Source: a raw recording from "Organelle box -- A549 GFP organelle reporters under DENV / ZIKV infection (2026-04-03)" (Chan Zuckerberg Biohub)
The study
Live A549 human lung adenocarcinoma cells, each well carrying one GFP-tagged organelle marker, were imaged in 3D every 6 hours on a spinning-disk confocal, either uninfected (two wells) or infected with Dengue or Zika virus. Filming began a few hours after virus was added to the infected wells; the dose is not given.

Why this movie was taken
It is one field of an uninfected control well (A2), for comparison with infected fields carrying the same marker. It is one of 16 uninfected fields; fields of one well may overlap and are not independent replicates. Left panel: GFP-tagged NCLN, a marker for endoplasmic reticulum, as a maximum projection that may not span the whole cell depth, shown at gamma 0.7 with fixed contrast; the brightest parts can saturate. Right panel: label-free phase of the same field, one plane. Scale 0.352 µm per pixel. There are only 4 frames, at 0, 6, 12 and 18 h after the first, so cells can move, divide or detach unseen between frames. Bleaching, drift and focus were not corrected. The archive's predicted nucleus and membrane channels are not shown.

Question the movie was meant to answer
How do the NCLN-GFP signal and the cells' number, shape and arrangement compare over 18 h without virus? The field was not chosen for any event and may be uneventful.

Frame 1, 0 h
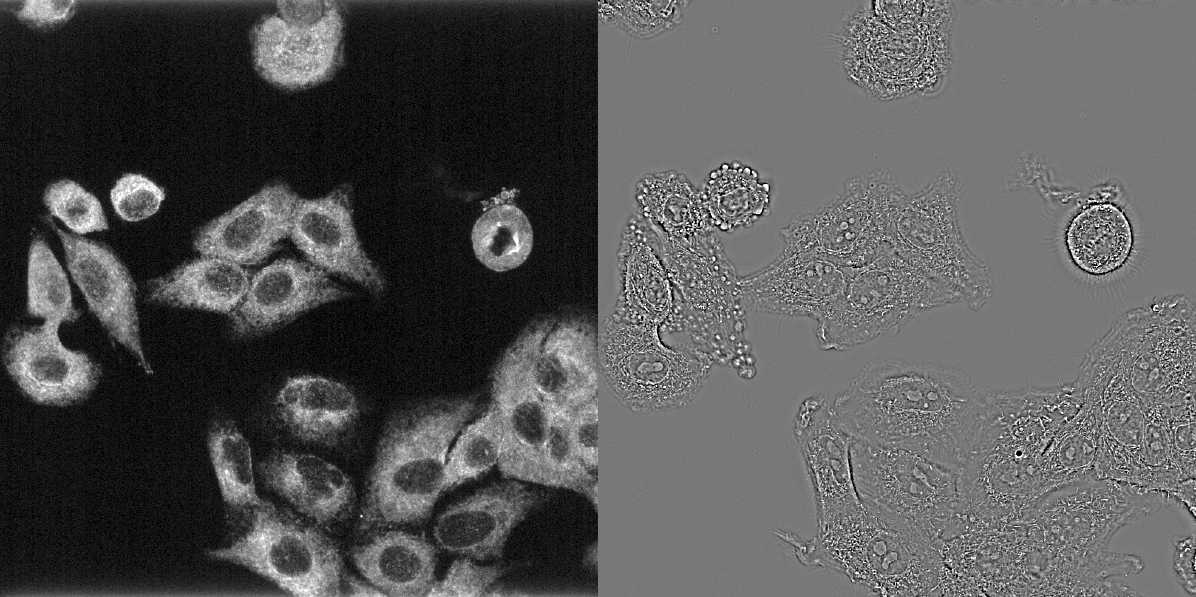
These A549 lung epithelial cells carry GFP on NCLN (nicalin), an ER membrane protein. Other work places it with TMEM147 and NOMO at the Sec61 translocon, where ribosomes insert multi-spanning proteins into the membrane (PMC7505659). Its signal therefore maps the ER, including the nuclear envelope, which is continuous with it. Dengue and Zika viruses replicate on remodelled ER membrane, so these uninfected cells show how far the ER, cell number and arrangement change through growth, migration and division alone.

Most cells are in interphase, spread in small islands with open substrate left to grow into. Their ER is densest around the nucleus and thins toward the periphery, while the nuclei stay dark, some edged by a fine NCLN rim. Two neighbouring cells in the lower island have lobed nuclei or small satellite nuclei outlined by ER, so nuclear irregularity exists here without virus.

One isolated cell is probably in mitosis: it has rounded up to about 21 µm across, fine retraction fibres radiate from it in phase, and its ER surrounds an irregular central clearing, as expected where chromosomes and spindle exclude membrane. At the left island, two compact cells are blebbing and an elongated neighbour carries small blebs along its edges too. Freshly divided daughters could explain the compact pair, but blebbing shared by three cells fits a group that has partly retracted, perhaps under stress; one frame cannot decide.

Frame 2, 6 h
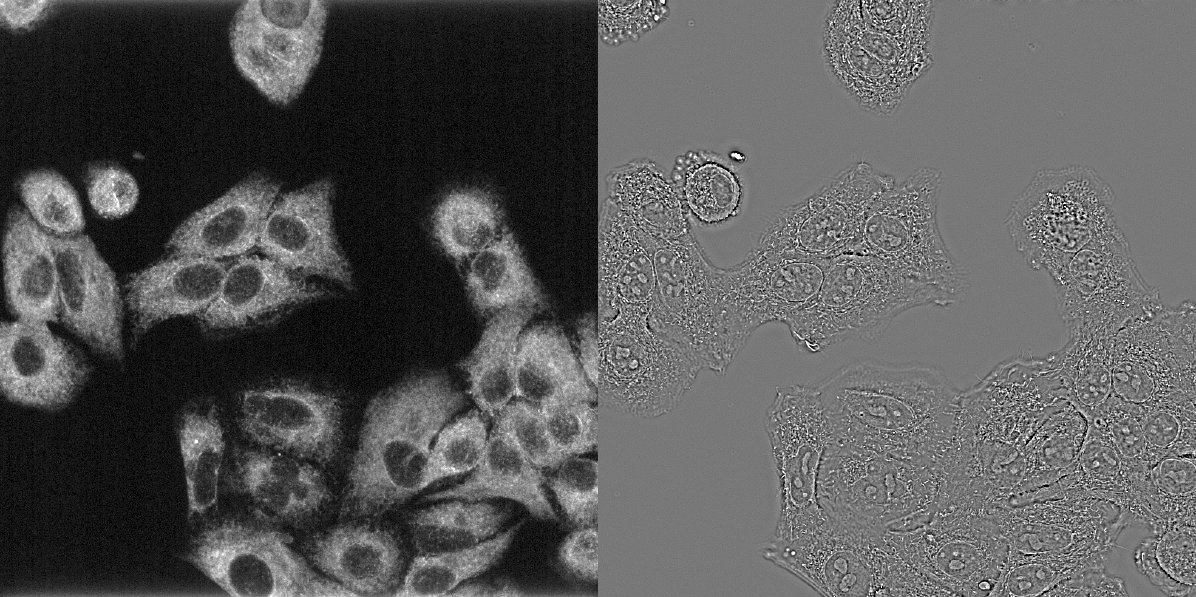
The rounded cell has very probably divided, supporting the mitosis reading: two flattened cells, each with its own nucleus surrounded by NCLN-labelled ER, now lie near its former position. As the daughters respread, the ER would have redistributed around re-formed nuclei. Division itself fell between frames, so a migrating neighbour cannot be fully excluded. The lower of the two now meets the neighbouring island, whose cells have rearranged and closed part of the gap.

The left island has respread. Its elongated cell has lost the edge blebs and flattened until it meets its neighbours, and one compact cell has stopped blebbing and widened, so the earlier retraction was reversible. The other compact cell stays round, about as small as before (near 280 µm²), with a few blebs; its state is unresolved.

A large cell in the lower island now has an ER-lined fold or lobe across its previously smooth nucleus, and a neighbour's nucleus is more deeply lobed, so nuclear shape changes within 6 h without virus. Elsewhere NCLN keeps its perinuclear pattern; the average signal over cells is about a tenth lower while cells cover more ground, which thinner spread cells or bleaching could produce. The shared 8 µm shift of the islands is stage drift, not migration.

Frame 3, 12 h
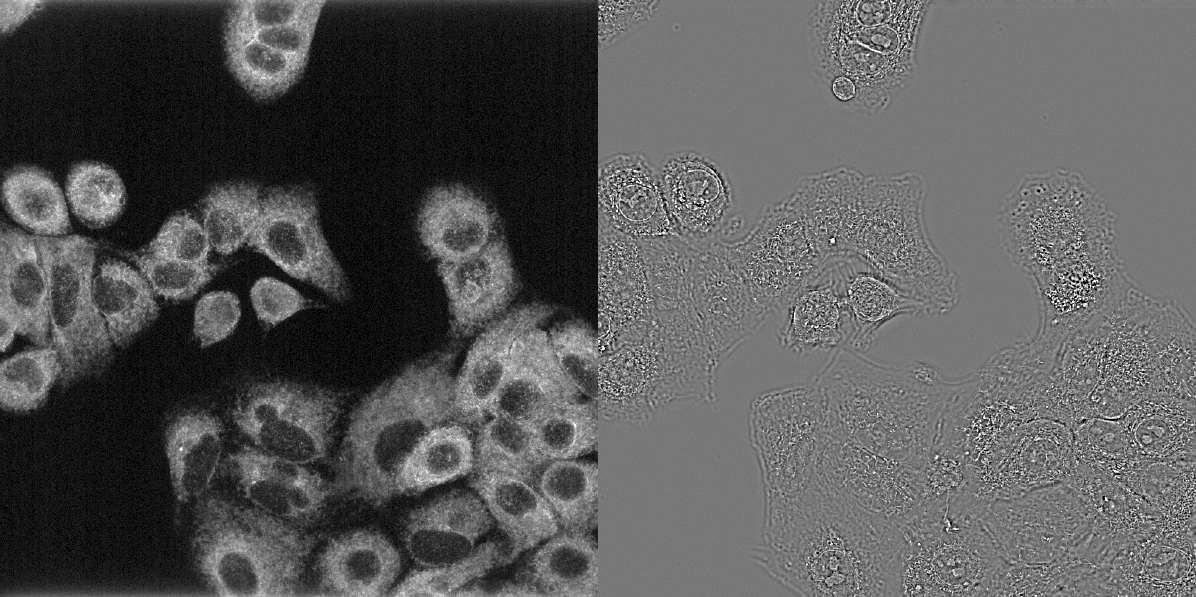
The central island has probably gained cells by division. Four broad cells have given way to two broad cells and two small-celled pairs: one pair still packed into the island, the other compact and separating below it, with thin fibres in phase and NCLN-labelled ER around each nucleus. The packed pair's nuclei cover only about 70 and 95 µm², against 125 to 165 µm² in the four cells at 6 h, as expected soon after mitosis, but no mitosis was caught. Lineage is uncertain because a cell between this island and the left one could have come from either.

At the left island, the unresolved round cell persists with fewer blebs and NCLN still filling it, and its footprint has grown by about a third, so it is slowly spreading rather than dying. Its neighbour also remains somewhat broader than at 6 h, with a clear nucleus, so its recovery holds.

In the upright pair, dense granules and ER rings over the nucleus lie in the lower cell, where at 6 h they lay in the upper. The cells may have swapped places, or each may have rearranged its own organelles; the phase plane is also less sharp here, which weakens comparison of granules but not of the ER rings.

The large cell's nuclear fold is gone or hidden under an overlapping neighbour; nearby nuclei remain lobed. NCLN's pattern is otherwise unchanged, and its average signal is slightly lower again as cells cover more substrate.

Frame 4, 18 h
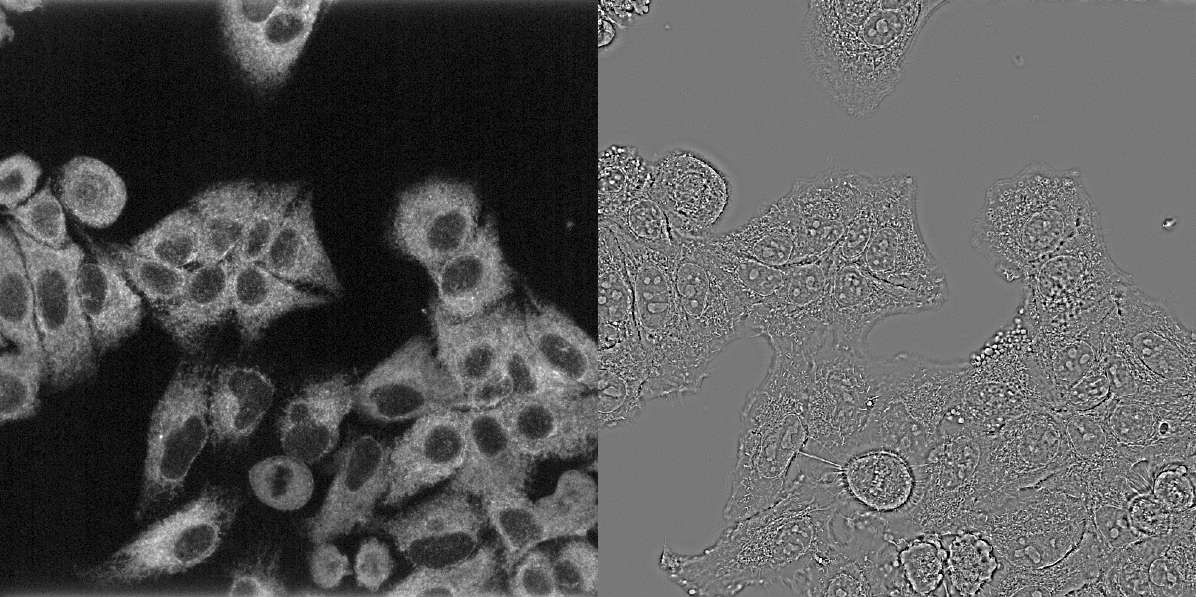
Cells are dividing in several places. One in the lower island is now in mitosis, the clearest case in this movie: it has rounded up on retraction fibres, and NCLN-labelled ER fills its cytoplasm around an irregular, plate-like clearing with no nuclear rim. This fits condensed chromosomes at late prometaphase or metaphase, after nuclear envelope membrane has been absorbed into the ER (PMC3501164). Below it, two small, blebbing cells stand where a spread cell lay at 12 h, and at the far edge of the same island two joined, rounded cells hang on retraction fibres. Both pairs are probably new daughters, though neither division was caught.

The compact central pair has respread and rejoined its island, supporting the daughter reading. That island now has about seven nuclei, one more than before, probably by division of a broad cell, since the cell at its left border is still outside and small nuclei now lie in the broad cell's place. Thin lamellae with sparse ER bridge it to the lower island.

Where the large cell lay, two weakly labelled cells each carry a smooth nucleus smaller than its own was, so it may have divided; its fold cannot be followed further. Lobed and satellite nuclei persist nearby. The left round cell is intact and still spreading. In the upright pair the granules are less dense but remain in the lower cell, with an ER ring beside its nucleus, so a swap stays possible. NCLN remains perinuclear; its average signal is about a fifth below the first frame, while cells cover about a third more substrate.

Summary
NCLN (nicalin), a protein of the ER membrane, maps where these A549 cells keep their ER: dense around the nucleus, continuous with its envelope, and sparse in spreading lamellae. Through 18 h without virus the cells kept this layout while dividing, respreading and packing together. At 0 h a rounded cell, probably mitotic, held its ER around a central clearing; by 6 h two flattened cells with ER around each nucleus lay near its place, very probably its daughters. The left island, partly retracted and blebbing at 0 h, had mostly respread by 6 h. The central island's four cells at 0 and 6 h became about six by 12 h, including two small-celled pairs, and about seven by 18 h, with division the likely main source. At 18 h a lower-island cell was in prometaphase or metaphase, its ER displaced by a plate-like clearing, and two rounded pairs in that island were probably new daughters. Open substrate narrowed as lamellae bridged the central and lower islands. Every division itself fell between frames.

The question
The movie answers partly. NCLN stayed perinuclear in interphase cells in all four frames; the clear departures were rounded cells, especially the mitotic ones at 0 and 18 h. The average signal over cells fell by about a fifth while cell-covered area rose by about a third. Another field of this well, a field of the second uninfected well, and one Zika and one dengue field dimmed similarly (12 to 22%), so the fall is not a virus effect; bleaching, thinner spread cells or lower expression could each cause it. Cell number rose, most clearly in the central island between 6 and 18 h, where cells became smaller and more closely packed. Most kept a spread epithelial shape, and no clear death was seen. Exact growth is uncertain, because six-hour gaps hide lineages and about 14 µm of stage drift moves cells across the field edge. Overlapping fields are not replicates, and so few fields cannot settle what virus changes.

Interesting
First, two neighbouring lower-island cells have lobed or satellite nuclei outlined by NCLN, with irregular nuclei there in every frame. Lobed nuclei also occur in the other uninfected fields checked, so they could be mistaken for a viral effect. They may reflect earlier chromosome missegregation or envelope deformation. The irregularity is clear; its cause is a guess. A DNA dye with lamin and centromere staining, and frequent imaging, would test it.

Second, a round cell at the left island stays intact and NCLN-filled for 18 h, and its footprint grows only slowly, from about 265 to 460 µm². It may have weak adhesion or be recovering from stress; a long mitotic arrest seems unlikely, since a nucleus is visible at the start and at later times. Confidence is moderate because identity is inferred across gaps. Vinculin, phospho-histone H3 and a caspase reporter would separate these.

Third, dense phase granules and ER rings in the upright pair lie in the upper cell at 6 h and the lower at 12 h, and remain in the lower, less dense, at 18 h. The granules could be lipid droplets or lysosomes; either the cells swapped places or each rearranged its organelles. Confidence is low; organelle dyes with ten-minute imaging would decide.

